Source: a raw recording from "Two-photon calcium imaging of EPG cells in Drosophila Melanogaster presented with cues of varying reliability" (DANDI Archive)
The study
The authors ask how the reliability of direction cues shapes the head-direction signal of EPG (compass) neurons in Drosophila, and how cues are combined and learned. EPG axons tile the protocerebral bridge, a row of glomeruli in which each half maps the full circle of directions.

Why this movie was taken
It is one of many recordings from flies given cues of varying reliability; nobody chose it for what it shows. A head-fixed adult female (fly 4, 60D05/GCaMP7f) walks on an air-supported ball under two-photon imaging. The visual cue is closed-loop (moves with the fly's turns): darkness until 19.8 s, then a dim stripe to the end. GCaMP7f brightens with calcium. The bridge runs across the frame. Top panel: fluorescence, mean of 14 planes. Bottom: same view, rise above each pixel's 20th percentile in the clip, more smoothed; leftover brain movement also shows there. 157 frames, 0 to 59.46 s (about 0.38 s apart), each averaging 3 volumes; rigid in-plane motion correction; fixed contrast; rotated, possibly mirrored; scale not recorded. Cumulative heading on the ball: 0° at 0 s, 310° at 12 s, 147° at 19.5 s, 462° at 30 s, 550° at 51 s, 458° at 52.5 s, 567° at 58.5 s.

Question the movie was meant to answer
Where in the bridge is calcium raised over time, and does its position, width or brightness change with the fly's turning or the switch in visual cue?

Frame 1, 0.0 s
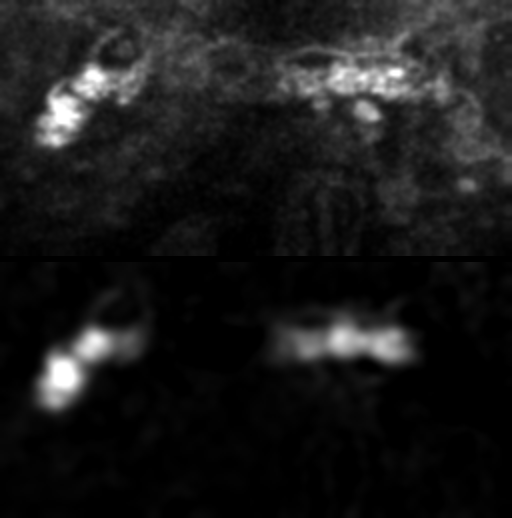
EPG neurons are the fly's compass cells. From other work, each takes input in one wedge of the ring-shaped ellipsoid body and sends an axon to one glomerulus of the protocerebral bridge. Recurrent excitation and broad inhibition, the latter partly through Delta7 neurons in the bridge, favour a single bump of activity on the ring. Because each half of the bridge carries the whole circle of directions, one bump should appear twice, once per half. PEN neurons push it around as the fly turns, and ring neurons anchor it to visual cues. This fly starts in darkness, so the compass has no visual cue and must rely largely on self-motion signals and its own persistence; the dim stripe at 19.8 s will test whether a weak cue changes the bump.

The network is already holding a heading estimate. GCaMP7f reports high calcium in the outer glomeruli of one half and in inner-to-middle glomeruli of the other, while the axons near the midline and at the opposite lateral end stay quiet. Both bumps span several glomeruli, and the outer one is brighter. The rounded bodies just below the bridge shine in raw fluorescence but show almost no rise above baseline, so they are probably labelled somata or neurites that are not strongly active now.

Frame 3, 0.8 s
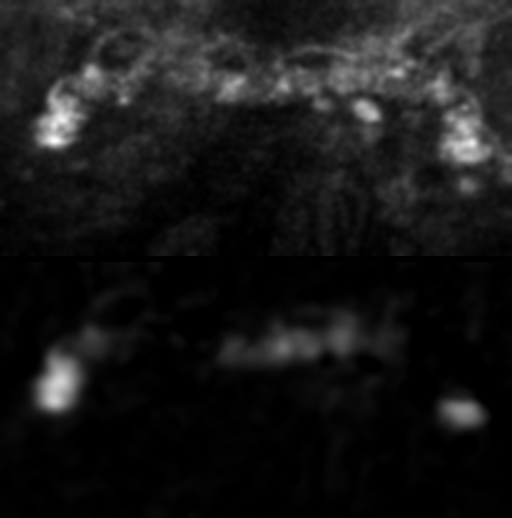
The compass bump is rotating: both copies slide the same way along the bridge, and each wraps from one end of its half to the other. In the half that held the outer bump, calcium falls in the more medial active glomeruli, stays highest at the lateral tip and begins to rise next to the midline. In the opposite half, the more lateral part of the active stretch fades while activity persists near the midline and the previously quiet lateral end lights up, faintly at 0.4 s and clearly by 0.8 s. These ends are neighbours on the ring, so the distant new signal fits one moving bump better than a second one.

The fly is turning fast in the dark, with heading climbing 127° in the first 1.5 s, so PEN neurons are probably pushing the bump; this sense of bump movement, which goes with rising heading, is forward. Peak calcium also drops. Glomeruli just left behind may be losing calcium while new ones are still gaining it, or the glomeruli near the wrap may simply give a weaker signal.

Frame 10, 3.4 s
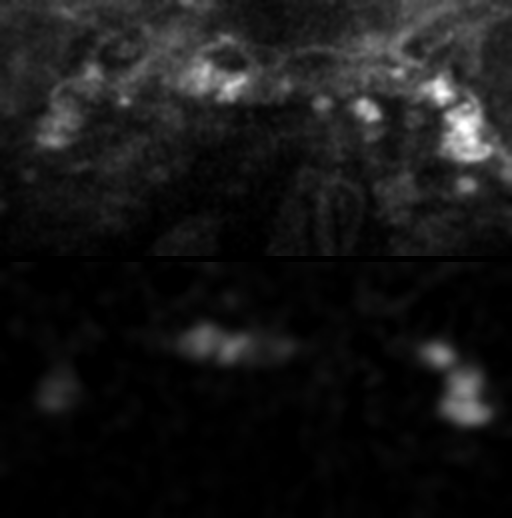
The compass bump completes its wrap and then slows, ending further round the ring in the same rotational sense. In the half where the bump began laterally, calcium has drained from the outer glomeruli and now sits mainly in the inner ones. In the opposite half the near-midline axons have gone quiet, while the lateral group has filled from the tip inward. This matched handover supports one bump read out twice.

Progress was uneven. Most of the handover was done by 1.1 s; the leading glomeruli dimmed at 2.3–2.7 s as the bump slipped back by about 25°, then rose again by 3.0 s as the old lateral tip emptied. Heading did much the same overall, gaining 127° by 1.5 s and only 9° more by 3.0 s, so a fast turn was followed by little net turning. The slip could be a brief turn back or jitter of the bump. The bodies just below the bridge stay steady, so axial brain movement is not needed to explain it.

With no visual cue, asymmetric PEN drive probably recruits the leading EPGs while inhibition quiets the trailing ones; GCaMP7f decay would slow the visible fading.

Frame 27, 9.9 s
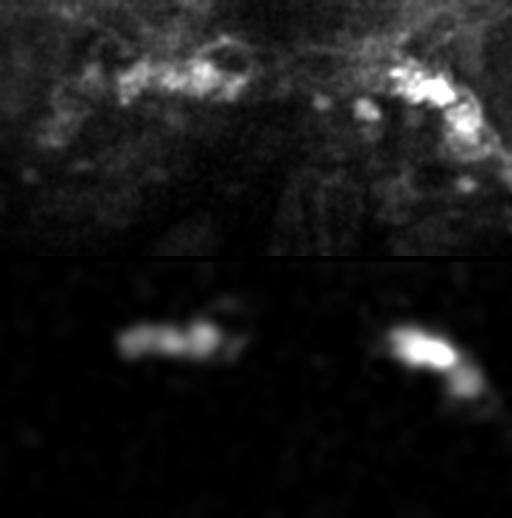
The compass bump holds its place for about five seconds although the fly keeps turning, then jumps forward. From 3.4 to 8.8 s the same EPG axons stay active: inner glomeruli in one half, the lateral group in the other. Heading meanwhile rises steadily, from 136° at 3.0 s to 193° at 7.5 s and 237° at 9.0 s, so the bump lags about 100° behind. Recurrent excitation probably sustains the estimate in the dark while slow turning drives PEN neurons too weakly to move it; in other work the bump in darkness also shifts slowly against true heading (PMC5440168). Faint calcium at the old lateral tip comes and goes at the bump's trailing edge, as in a small rocking of the bump.

By 9.9 s both copies have jumped along the bridge, one outward and the other inward from its lateral end, whose tip has dimmed. The inward-moving copy brightens most. The jump, about 50°, comes as heading goes from 237° at 9.0 s to 287° at 10.5 s, so a faster turn probably engaged PEN neurons strongly enough. The bump regains little of the lost ground and still lies well short of its starting glomeruli.

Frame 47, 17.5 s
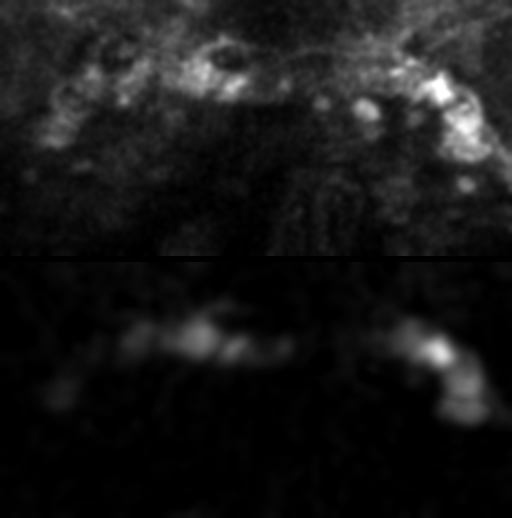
The compass stops making net progress, rocks in place and then begins to swing back. From 9.9 to 14.5 s the bump stays in the middle of each half but shifts to and fro by up to about 60°: it is furthest forward at 12.2 s, back toward its lateral-end position at 13.3 s and forward again at 14.1 s. It stops short of its starting glomeruli, as expected for a peak heading of 310° at 12 s rather than a full turn. At 14.9–15.2 s both copies reverse again, one inward and the other toward its lateral end. They return by 16.0–16.4 s, then reverse by 17.2–17.5 s.

The fly turns back in bouts that the bump follows: heading is 259° at 13.5 s, 218° at 15 s, 250° at 16.5 s and 191° at 18 s, so the opposite PEN population probably pulls the bump each time heading falls. During each reversal the peak dims and calcium spreads over more glomeruli. At 17.5 s faint activity appears near the midline and at the opposite tip of the same half, ring neighbours ahead of a backward-moving bump. The bodies below the bridge stay steady, so the dimming is not axial movement; a bump in transit, or glomeruli that signal less strongly, could explain it.

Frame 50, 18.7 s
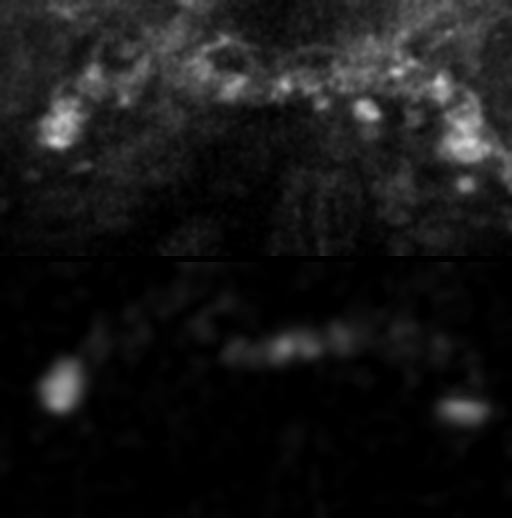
The compass bump completes the backward swing, wrapping around the ring while the fly is still in the dark. Until 18.3 s the old peaks, at the inner-to-middle axons of one half and the outer bend of the other, mostly fade while calcium builds at both lateral tips and near the midline. By 18.7 s the handover is nearly complete: the old peaks are almost gone, one tip has brightened strongly, the other remains active and both sides of the midline are lit. Lateral and midline ends are ring neighbours, so each half still carries one bump, split by the wrap.

The pattern resembles that at 0.8 s, reached from the opposite direction. This fits the heading falling from 310° at 12 s to 147° by 19.5 s, so turn-driven PEN input probably pushed the bump while inhibition silenced trailing EPGs. The faint 17.5 s signals were therefore its leading edge. Axial movement alone would not easily produce this ordered transfer.

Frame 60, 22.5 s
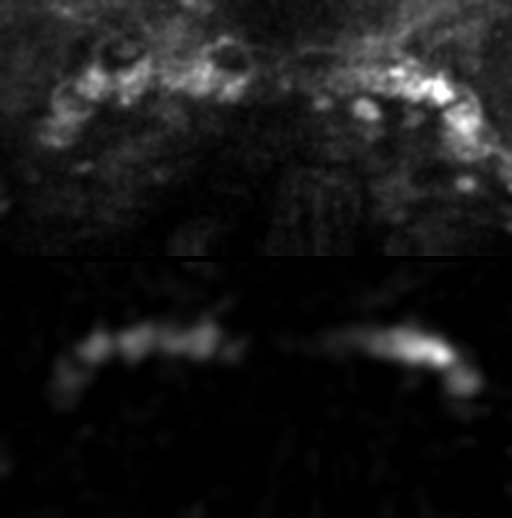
The dim stripe causes no instant jump in the compass bump, but within three seconds the bump swings back through the wrap. EPG axons at both lateral tips and beside the midline keep much the same pattern until 19.8 s, when the stripe appears. By 21.3 s calcium has shifted inward from one tip and into the inner axons of the opposite half. It partly retreats at 21.7 s, then advances sharply: by 22.5 s the midline is quiet and the bump lies in the outer bend of one half and broadly across the other.

This direction reverses the earlier backward swing and fits heading rising from 147° at 19.5 s to 462° at 30 s. A turn probably engaged PEN neurons, and turning speed or visual ring-neuron input could explain the strong peak. The stripe's effect cannot be separated from movement here. The copies differ: one is bright and compact, the other dimmer and broader, perhaps smeared by averaging during motion.

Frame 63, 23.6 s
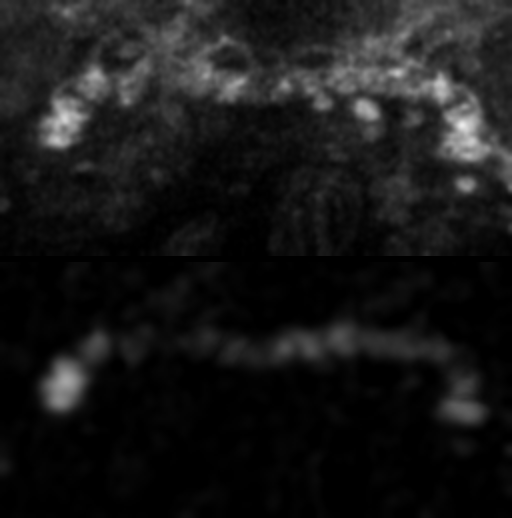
The compass bump loses its shape and slips backward into the wrap, against its rotation since the stripe appeared. At 22.9 s it dims in place, and by 23.3 s calcium lies weakly over almost the whole bridge with no clear peak. By 23.6 s it gathers again at the lateral tips and beside the midline. In one half, calcium drains from the outer bend while the tip stays lit and the inner axons gain. In the other half, the broad activity fades except for a weak residue toward the midline, while the lateral tip becomes the strongest site. This is the forward entry of 21.7–22.5 s run in reverse.

Heading does fall, from 302° at 22.5 s to 274° at 24 s, but by only 28°, whereas the bump shifts by roughly half a circle. Calcium summed along the bridge drops only modestly, so activity mostly spreads out rather than switches off. Quick turns to and fro could be smeared by averaging and by slow GCaMP7f decay, or inhibition may briefly fail to confine the bump; other authors have suggested that a weakened bump lets fluctuations elsewhere on the ring move it (PMC5440168).

The dim stripe has therefore not kept the bump visibly sharper or better tied to heading at this moment.

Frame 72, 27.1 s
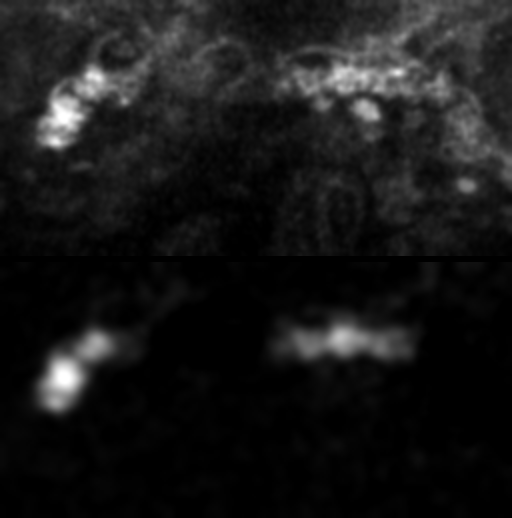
The compass bump re-forms as two compact copies in the glomeruli it held at the start of the recording. By 25.2 s the lateral tip of one half has emptied and its calcium sits in the inner-to-middle axons. In the opposite half the residue toward the midline has faded, while the lateral group has brightened and filled inward from the tip. The peak then strengthens in nearly the same place; a small forward shift at 26.3–26.7 s reverses by 27.1 s and may be only a heading wobble.

Frame by frame, calcium moves further in the backward sense, although heading rises from 274° at 24 s to 355° at 25.5 s. Yet the bump ends where the starting offset predicts: heading is 355° at 25.5 s and 389° (29° within the circle) at 27 s, close to the 0° at which these glomeruli were first active. The weak, flat profile may thus have been replaced by a new peak at about the right place rather than pushed there by PEN neurons, with recurrent excitation rebuilding one peak and inhibition silencing the flanks. A turn too fast for these frames could look similar.

The dim stripe, through ring neurons, might have helped choose the place. Since the starting offset was set in darkness and had drifted since, agreement by chance is also possible.

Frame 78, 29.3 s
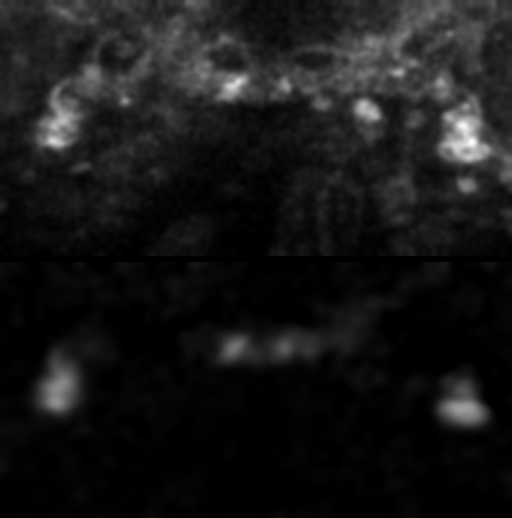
The compass bump holds until about 27.8 s, then rotates forward into the wrap as the fly turns. In one half, EPG activity retreats from the lateral group's inner edge to its tip and dims, and by 29.3 s the axons beside the midline light up. In the other half, the inner-to-middle activity slides toward the midline and fades, while the lateral tip, faint at 28.6 s, grows steadily and becomes one of the strongest sites. The order repeats the first wrap at 0.4–1.1 s, and both halves again match one bump read out twice.

Heading rises from 389° at 27 s to 447° at 28.5 s and 462° at 30 s, about the amount and direction the bump moves, so turn-driven PEN input is the simplest cause. The bump has again started from its 0 s glomeruli, and it is following heading with much the same offset as then. The dim stripe is on, yet the peak still dims at the wrap, as it did in darkness; turning and position on the bridge remain simpler explanations than a changed visual drive.

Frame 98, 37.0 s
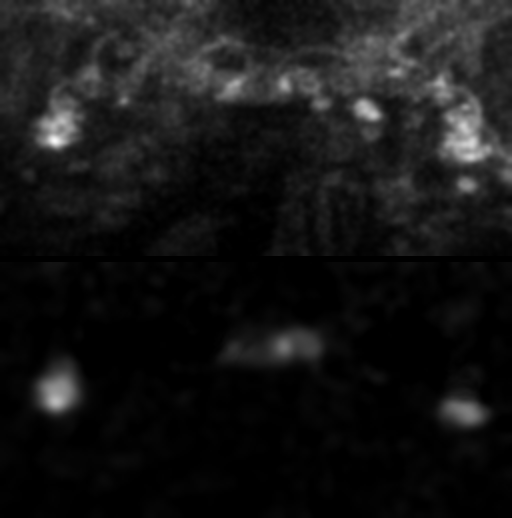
The compass bump stops travelling round the ring and rocks back and forth about the wrap. By 30.5 s it has given back part of its forward move: one lateral tip strengthens, the opposite one narrows, and calcium beside the midline shifts across it. The bump then moves forward by 32.0–32.4 s, returns by 33.2–34.3 s, moves forward again by 35.1 s, reaching the outer bend of one half, and is back by 37.0 s. Each forward swing dims one tip as the opposite lateral group fills and the other half's inner axons brighten, a matched exchange that axial movement would not easily give.

The fly is hardly turning overall: heading samples stay between 462° and 495° from 30 to 37.5 s, while the bump swings by some 70–80°. Brief alternating turns between samples could switch PEN drive from side to side, or the bump may jitter within its weak visual tether. The resting pattern at 30.5 s (about 102° within the circle) resembles that near 19.5 s (147°), so the offset differs by some 45–55° between the end of darkness and now.

The split, modest peaks persist at 34.3 s with little apparent movement, so the dimming I linked to transit partly reflects position at the wrap.

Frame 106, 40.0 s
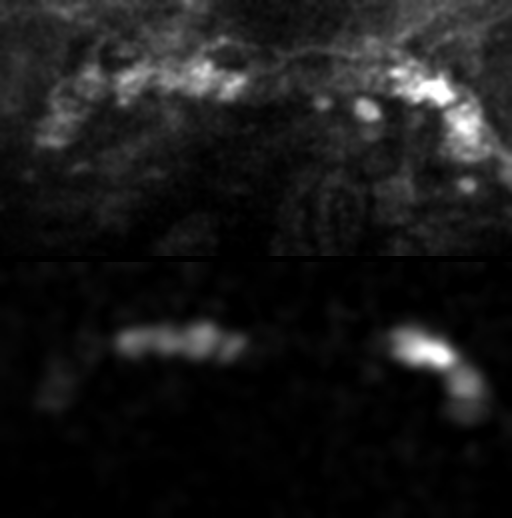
The compass bump slips slightly backward, then rotates forward out of the wrap. Up to 38.1 s, calcium strengthens at one lateral tip, fades at the other, and moves from the midline into that second half's inner-to-middle axons. By 38.5 s this has flipped: the second half's lateral group fills, while the first half's tip dims and its inner axons light up. The bump then makes little net progress until 39.6 s, with calcium thinly spread. By 40.0 s it has consolidated in the second half's outer bend and the first half's inner-to-middle axons, leaving the midline quiet.

The fly turns as the bump advances: heading rises from 489° at 37.5 s to 539° at 39 s and 561° at 40.5 s. The forward-driving PEN population probably acts in two bursts, with recurrent excitation and inhibition then sharpening the peak. The pattern closely matches that at 9.9 s, reached in darkness by the same forward step.

The copy in the outer bend is again the brighter and more compact one, as at 9.9 and 22.5 s, so that asymmetry probably reflects anatomy or labelling more than the motion smear I suggested.

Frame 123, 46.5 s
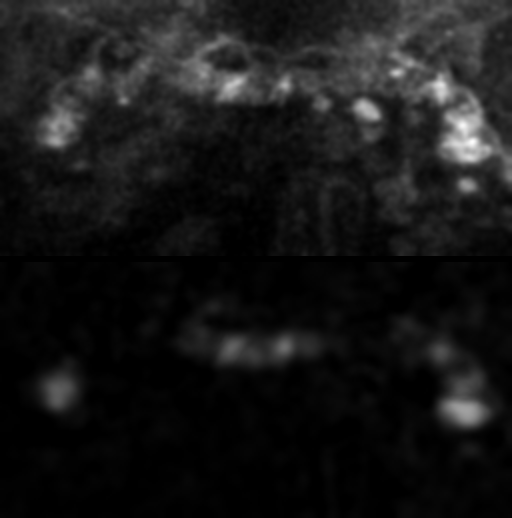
The compass bump dips backward, advances to its brightest, most compact state of this stretch, then swings backward into the wrap. At 41.2 s both copies dim as calcium shifts toward one lateral tip and, in the other half, toward the midline. By 42.3 s this has reversed, and from 42.7 to 44.2 s activity lies further inward from that tip while the other copy lies further outward. The sense then flips: by 45.4 s the lateral group refills, and by 46.5 s both tips and the midline axons are lit while the old peaks fade.

Opposing PEN populations are probably taking turns as the fly turns to and fro. Heading dips from 561° at 40.5 s to 544° at 42 s, is 553° at 43.5 s, and falls to 495° at 45 s and 486° at 46.5 s, the same order of directions as the bump. The bump moves further than heading, however, by about 140° for the final fall of some 70°.

The stripe is on throughout, so the bump's changing brightness cannot come from cue presence alone. The same middle and outer-bend glomeruli were also brightest at 12.2 and 16.0 s in darkness, which points to where the bump sits. The dimming at 41.2 s goes with a small backward move away from them.

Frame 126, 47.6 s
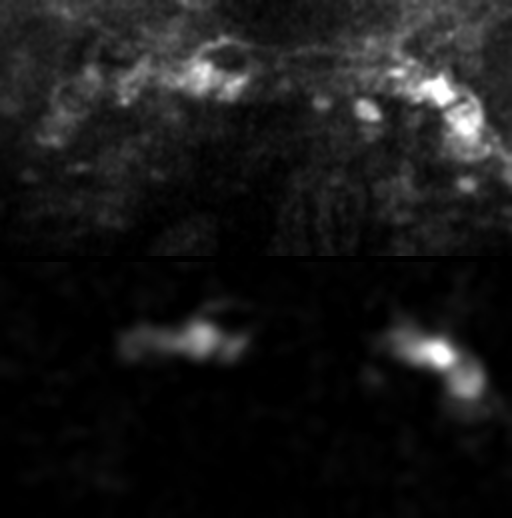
The compass bump's backward swing stops at the wrap, and within about 1 s it rotates forward again toward the EPG axons it had just left. In one half, calcium draws inward from the lateral tip to the outer bend, which becomes the brightest site by 47.6 s. In the other half, the lateral tip empties by 47.3 s while activity moves from the midline outward into a broad inner-to-middle stretch. The midline clears too, so each half again carries one unsplit copy.

The fly is turning forward again, with heading rising from 486° at 46.5 s to 528° at 48 s, so PEN drive has probably switched sides; recurrent excitation then rebuilds the peak as inhibition silences the far side of the wrap. The tip's slower fading may include GCaMP7f decay. The bump moves about 80° by 47.6 s, more than the sampled 42° turn, as it did on the way in.

The peak brightens while the bump is still moving, so motion alone does not dim it.

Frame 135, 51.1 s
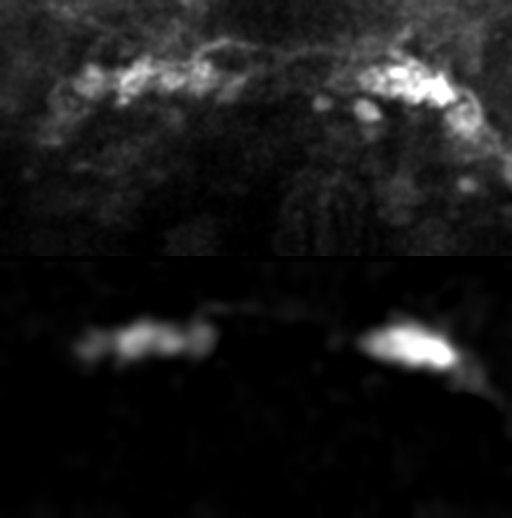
The compass bump keeps rotating forward, interrupted by one brief backward slip, and settles into a strong peak in the middle of each half. Until 49.6 s, EPG calcium creeps inward from the outer bend in one half and outward from the inner axons in the other. At 50.3 s both copies slip back and dim, then by 51.1 s they rebound past their earlier position: the lateral edge of the bend has mostly faded, and the bump is broad and very bright. The matched shifts and the steady bodies below the bridge argue against axial movement.

Forward-driving PEN input probably outweighs a short opposite turn, with recurrent excitation rebuilding the peak. Heading agrees in direction, going from 528° at 48 s to 550° at 51 s.

The bump (heading 190° within the circle) sits where it did at 12.2 s in darkness, when heading was near 310°, and at 16.0–16.4 s, when it was near 250°. The same place on the ring has therefore stood for headings some 60–120° apart, so the offset has drifted. The dim stripe may tether the compass only loosely, although coarse heading samples limit this comparison.

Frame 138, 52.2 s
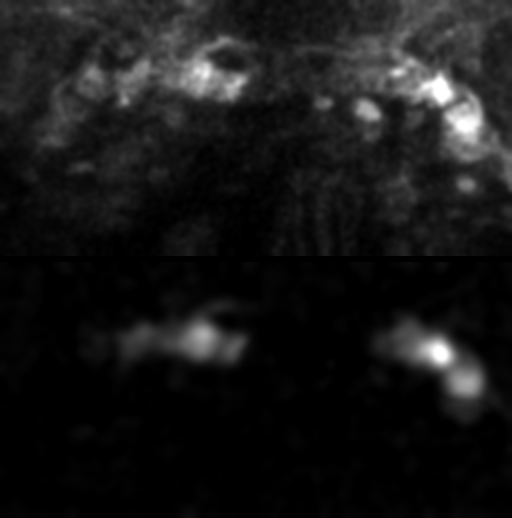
The compass bump reverses and rotates backward, toward the outer axons it held before 51.1 s. Little moves until 51.5 s. By 51.8 s the outer bend of one half lights up laterally, and by 52.2 s it holds strong calcium while the EPG axons medial to the peak fade. In the other half, activity shifts inward toward the midline and the lateral axons dim. This matched shift argues for rotation, with asymmetric PEN drive probably recruiting the leading EPGs as inhibition and GCaMP7f decay quiet the trailing ones. The peak dims and narrows rather than broadening, unlike in several earlier transits.

The fly is making one of its largest sampled turns: heading falls from 550° at 51 s to 458° at 52.5 s. Backward bump movement with falling heading is what the compass did at 17–19 s and 44–46.5 s, so turn-driven PEN input explains it without any special pull from the stripe. By 52.2 s the bump has moved about 60°, with the turn perhaps still under way or calcium lagging behind it.

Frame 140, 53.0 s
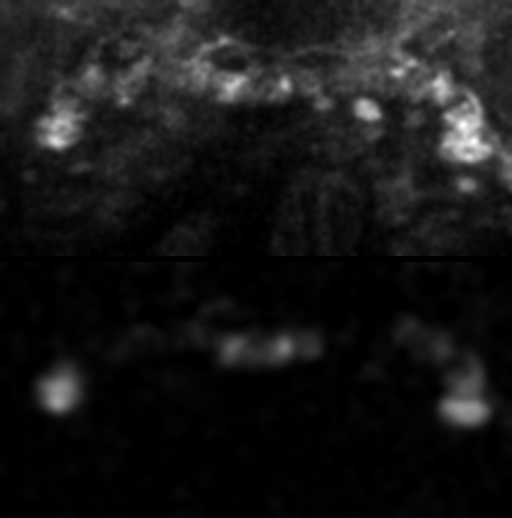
The compass bump carries on backward from the outer axons into the wrap. In one half, EPG calcium drains from the outer bend and gathers at the lateral tip. In the other, the inner peak collapses toward the midline while the lateral tip, quiet at 52.2 s, lights up by 52.6 s and strengthens by 53.0 s. Calcium now lies on both sides of the midline. Most of the handover takes about 0.4 s, and the bodies below the bridge stay steady, which argues against axial movement.

The peak dims and splits as in earlier wraps, so the compactness I noted at 52.2 s was only an early phase. Leading EPGs are probably still filling as trailing ones are inhibited.

The whole backward move since 51.1 s is about 150°, larger than the 92° by which heading fell between 51 and 52.5 s. It brings the bump back near the wrap at a heading of 98° within the circle, roughly where it lay at 30.5 s near 102°. Much of the offset difference seen at 51 s has gone, which could reflect a pull from the dim stripe, an overshooting PEN drive or a turn missed by the samples.

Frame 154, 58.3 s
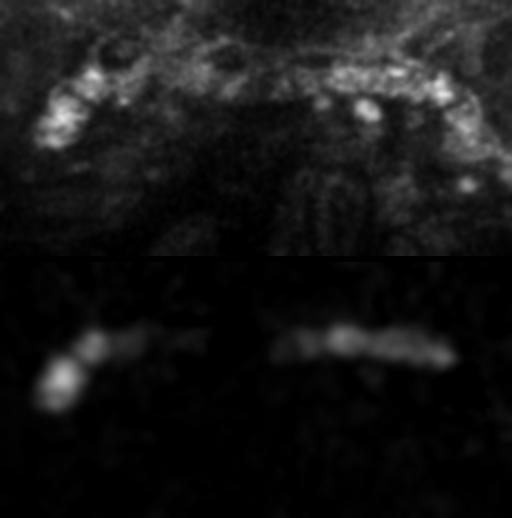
The compass bump waits at the wrap, flattens out and re-forms on the wrap's other side. Until 56.0 s, EPG calcium stays at both lateral tips and beside the midline, rocking slightly, although heading climbs from 473° at 54 s to 540° at 55.5 s. At 56.8–57.2 s the bump leans forward, lighting the outer bend of one half and the inner-to-middle axons of the other, while weak activity covers almost the whole bridge. By 57.6 s it has gathered at the lateral tip again. By 58.3 s one half holds a compact lateral group that has filled inward; in the other half the tip has emptied and calcium runs from the inner axons to the outer bend, with the midline nearly quiet.

The forward lean fits the turn to 587° by 57 s and probably reflects PEN drive. The rest does not: frame by frame the bump then moves backward by about half a circle, while heading falls only 20°, to 567° at 58.5 s. The same sequence of flattening and backward re-forming occurred from 22.9 to 25.2 s. Weakened inhibition, or fast turns blurred by averaging and slow GCaMP7f decay, could explain it.

Heading is near its value at 51 s (207° versus 190° within the circle), yet the bump is about 100° away from where it was then, so the offset has shifted.

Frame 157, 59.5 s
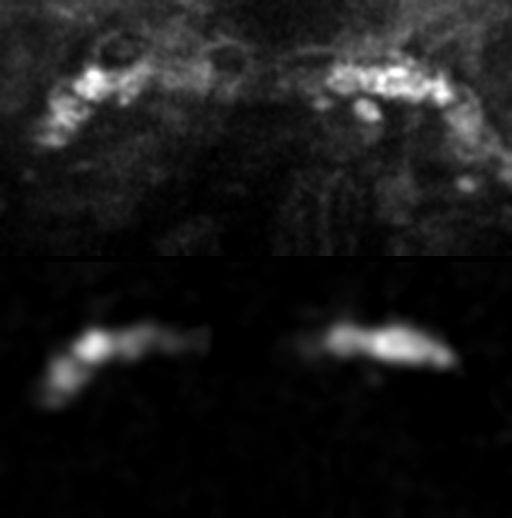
The compass bump keeps drifting backward, away from the wrap, and gathers into a stronger peak. In one half, EPG calcium drains from the lateral tip while the peak steps inward to the glomeruli at the bend and those medial to them fill. In the other half, the axons nearest the midline fade and the peak moves outward from the inner to the middle axons and the outer bend. The shift is gradual until 59.1 s, then both new peaks brighten sharply by 59.5 s. The bodies below the bridge stay nearly constant, so axial movement probably does not explain the rise.

Heading had begun to fall, from 587° at 57 s to 567° at 58.5 s, so backward-driving PEN input may still be pushing the bump while recurrent excitation builds the leading EPGs and inhibition, with GCaMP7f decay, clears the trailing ones.

The bump only partly overlaps its 51.1 s position and is centred some 65° from it; its closest match is the pattern at 25.2 s and at 0 s. The last heading given (207° within the circle at 58.5 s) is close to the 190° at 51 s, so the offset differs between the two times even with the stripe on. The clip ends before it is clear whether the bump settles here.

